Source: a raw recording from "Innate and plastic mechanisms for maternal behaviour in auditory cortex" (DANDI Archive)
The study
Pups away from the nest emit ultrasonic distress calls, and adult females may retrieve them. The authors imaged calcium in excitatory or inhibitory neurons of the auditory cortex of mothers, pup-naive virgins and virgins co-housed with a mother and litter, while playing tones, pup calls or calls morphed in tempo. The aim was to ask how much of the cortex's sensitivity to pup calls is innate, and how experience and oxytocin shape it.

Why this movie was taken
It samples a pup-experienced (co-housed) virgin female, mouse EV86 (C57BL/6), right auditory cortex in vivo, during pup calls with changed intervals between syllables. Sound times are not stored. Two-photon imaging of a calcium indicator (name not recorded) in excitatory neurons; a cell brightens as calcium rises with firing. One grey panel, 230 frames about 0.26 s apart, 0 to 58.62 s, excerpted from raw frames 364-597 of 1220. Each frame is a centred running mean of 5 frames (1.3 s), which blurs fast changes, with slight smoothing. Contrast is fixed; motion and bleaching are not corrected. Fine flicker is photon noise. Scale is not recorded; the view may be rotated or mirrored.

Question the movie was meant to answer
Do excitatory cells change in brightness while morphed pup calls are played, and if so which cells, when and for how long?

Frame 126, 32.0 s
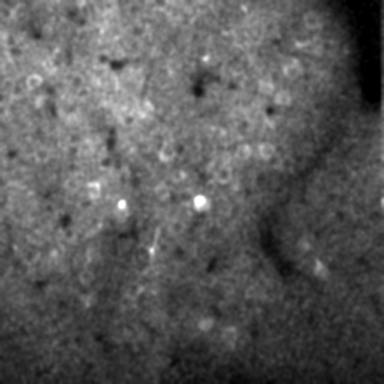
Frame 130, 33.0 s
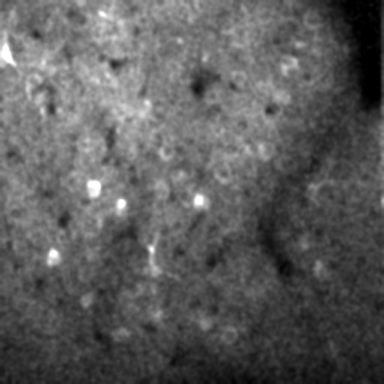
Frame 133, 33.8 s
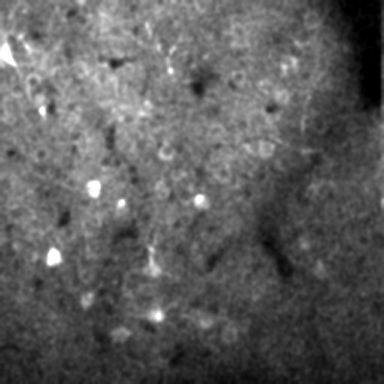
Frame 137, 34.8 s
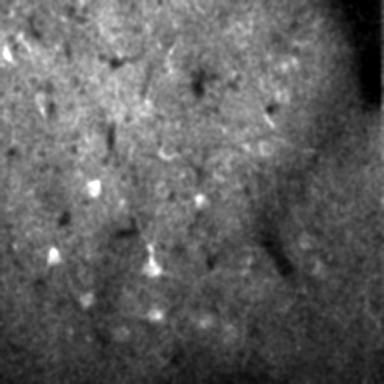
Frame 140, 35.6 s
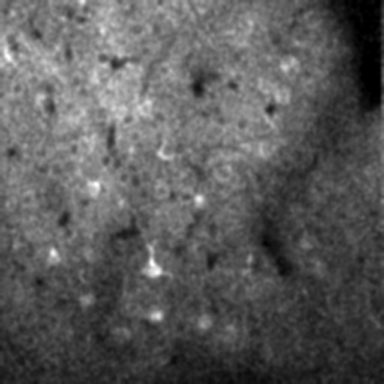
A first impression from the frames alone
One pyramidal neuron lights dendrite first, soma about 3 s later, and the lit upper branch seems to switch. Seen: at 31.7-32.0 s only a swelling and a thin branch leaning away from the vessel gap are bright, with no soma below. At 33.0 s a trunk and faint base appear, and two branches seem to leave the swelling. By 34.8-35.6 s the soma is full and bright, the first branch has faded, and the branch leaning toward the vessel gap remains. Back-propagating spikes should load soma and proximal dendrite almost together on this time scale. A lag of seconds would fit a local dendritic event, or input to one branch before the other, that finally drives the soma. A slow axial shift or overlapping neurons could look the same. The notes record the filling order but not the branch switch.

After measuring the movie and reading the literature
Branch lights before the cell body below it
Once in a one-minute recording of mouse auditory cortex, a thin branch brightened about one and a half seconds before the cell body beneath it, but a flat image cannot show whether that branch belongs to that cell or to another one crossing it.

The test that would decide ownership of the branch, a z-stack or sparse label, does not exist here. What follows is one event in one cell.

The order is real. A bead and a thin branch brighten at about 31.5 s; the cell body beneath follows. Half-peak comes at frame 125 for bead and branch, 129 for the trunk and 131 for the soma. Undoing the five-frame average puts onset near frame 124 for the bead and 130-131 for trunk and soma: a lag of 1.5-1.8 s, or 2.6 s between peaks. Averaging acts equally on all parts and cannot make this order. A small field movement at soma onset was corrected. Quiet static pixels kept their appearance, although two looser measures dipped, and a local tilt was not tested.

The branch switch is not supported as described. The first branch fades by about 40% but stays lit until the soma decays; the second is faint and no brighter than a control line.

Whether activity passes from dendrite to soma within one neuron cannot be told. I lean to superposition, at about 55%. The bead dims as the soma and trunk switch on. Bead plus first branch separate from soma plus trunk. Two puncta beyond the soma share the early timing, and one recurs with bead and trunk at frames 198-202. An oblique neuron visibly overlaps the site at other times.

Several results go against this. The soma region rises early to about 16% of its later level. In the weak repeat the soma is at most 2.8 SD in its trace, yet in the map it stands almost as high as the first branch and trunk. The trunk lights with the bead and seems to end near the soma. The similarity of the two episodes below the soma, 0.40, does not exceed the largest chance value, 0.44. The component map was built by subtracting the soma's trace, so it favours a soma-free pattern, and other cells share the early timing. A local dendritic event followed by firing keeps about 35%.

None of five other movies gave a convincing case, but of 21 flagged components there only five were inspected fully; absence is not shown.

The source paper was not readable. The nearest paper opened, PMC13475495, reports dendritic events often followed by somatic activity in CA3, with morphology checked. PMC6974354 warns that overlapping neurites imitate such events. What would be new, a proximal case in auditory cortex, is not established. Projection of overlapping processes into one plane could have produced the whole sequence, so interest is low.

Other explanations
(1) Local apical event in the same neuron followed by its firing: about 35%. For: bead on the trunk line and lit in both phases; faint early soma signal; trunk lit with bead at frames 198-202. Against: swelling dips as soma begins; early puncta on the far side of the soma; proximal dendrites usually follow the soma (PMC13475495). Untested: anatomical continuity.
(2) Axial shift or tilt bringing the soma into focus late: about 7%. For: 0.7 raw-px displacement at soma onset and the dips in the two looser static measures. Against: strict quiet-pixel similarity unchanged; similar displacement near frame 44 brings no soma. Local tilt at this cell was not tested.
(3) Same neuron active at once, the soma only looking late through buffering or dilution: about 3%. Against: abrupt trunk-and-soma step 6-7 frames late.
(4) Noise or averaging as the cause of the order: under 1%; swelling peak exceeds 20 SD, and the 5-frame mean treats all ROIs alike.

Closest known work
NEAREST, opened (passages): PMC13475495, CA3 pyramidal cells in vivo. Fast dendritically initiated Ca2+ events, weak or absent at the soma, often followed by increased somatic activity (64 events in nine cells shown in one figure). Same: dendrite first, soma after. Different: hippocampus, distal dendrites >=150 um from soma, footprints matched to morphology to exclude other cells. Left as new here, if the branch is this cell's: a proximal branch in auditory cortex, one event; nothing established.
PMC6974354, opened: V1 layer 5; branch-specific transients <3%, 1.4% of tuft events without soma; warns that overlapping neurites and movement mimic local dendritic events.
PMC6821494, opened (passages): motor cortex; most dendritic transients coincide with global events; examples of branch-specific activity with imaged contiguous dendrite and 3D registration.
PMC9233502, opened (passages): auditory cortex L2/3 tuft and basal dendrites in anaesthetised mice, z-stacks to the parent soma; learning-related compartment differences; no soma-lag event in the passages read.
PMC8815790, abstract only: false transients from neighbouring sources.

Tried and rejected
Field-wide axial drift: looser measures dipped during the population event (static correlation; dark pixels 0.87 to 0.69), the strict quiet-pixel measure did not; unlikely, not excluded locally. Saturation as the cause of the swelling's dip: rejected for the frames checked. Swelling halo as the source of the early soma rise: a control disc at similar distance was -21. Clean branch switch: not supported. Latency scan of all movies: 24 of 163 components flagged, many at edges; not all inspected.

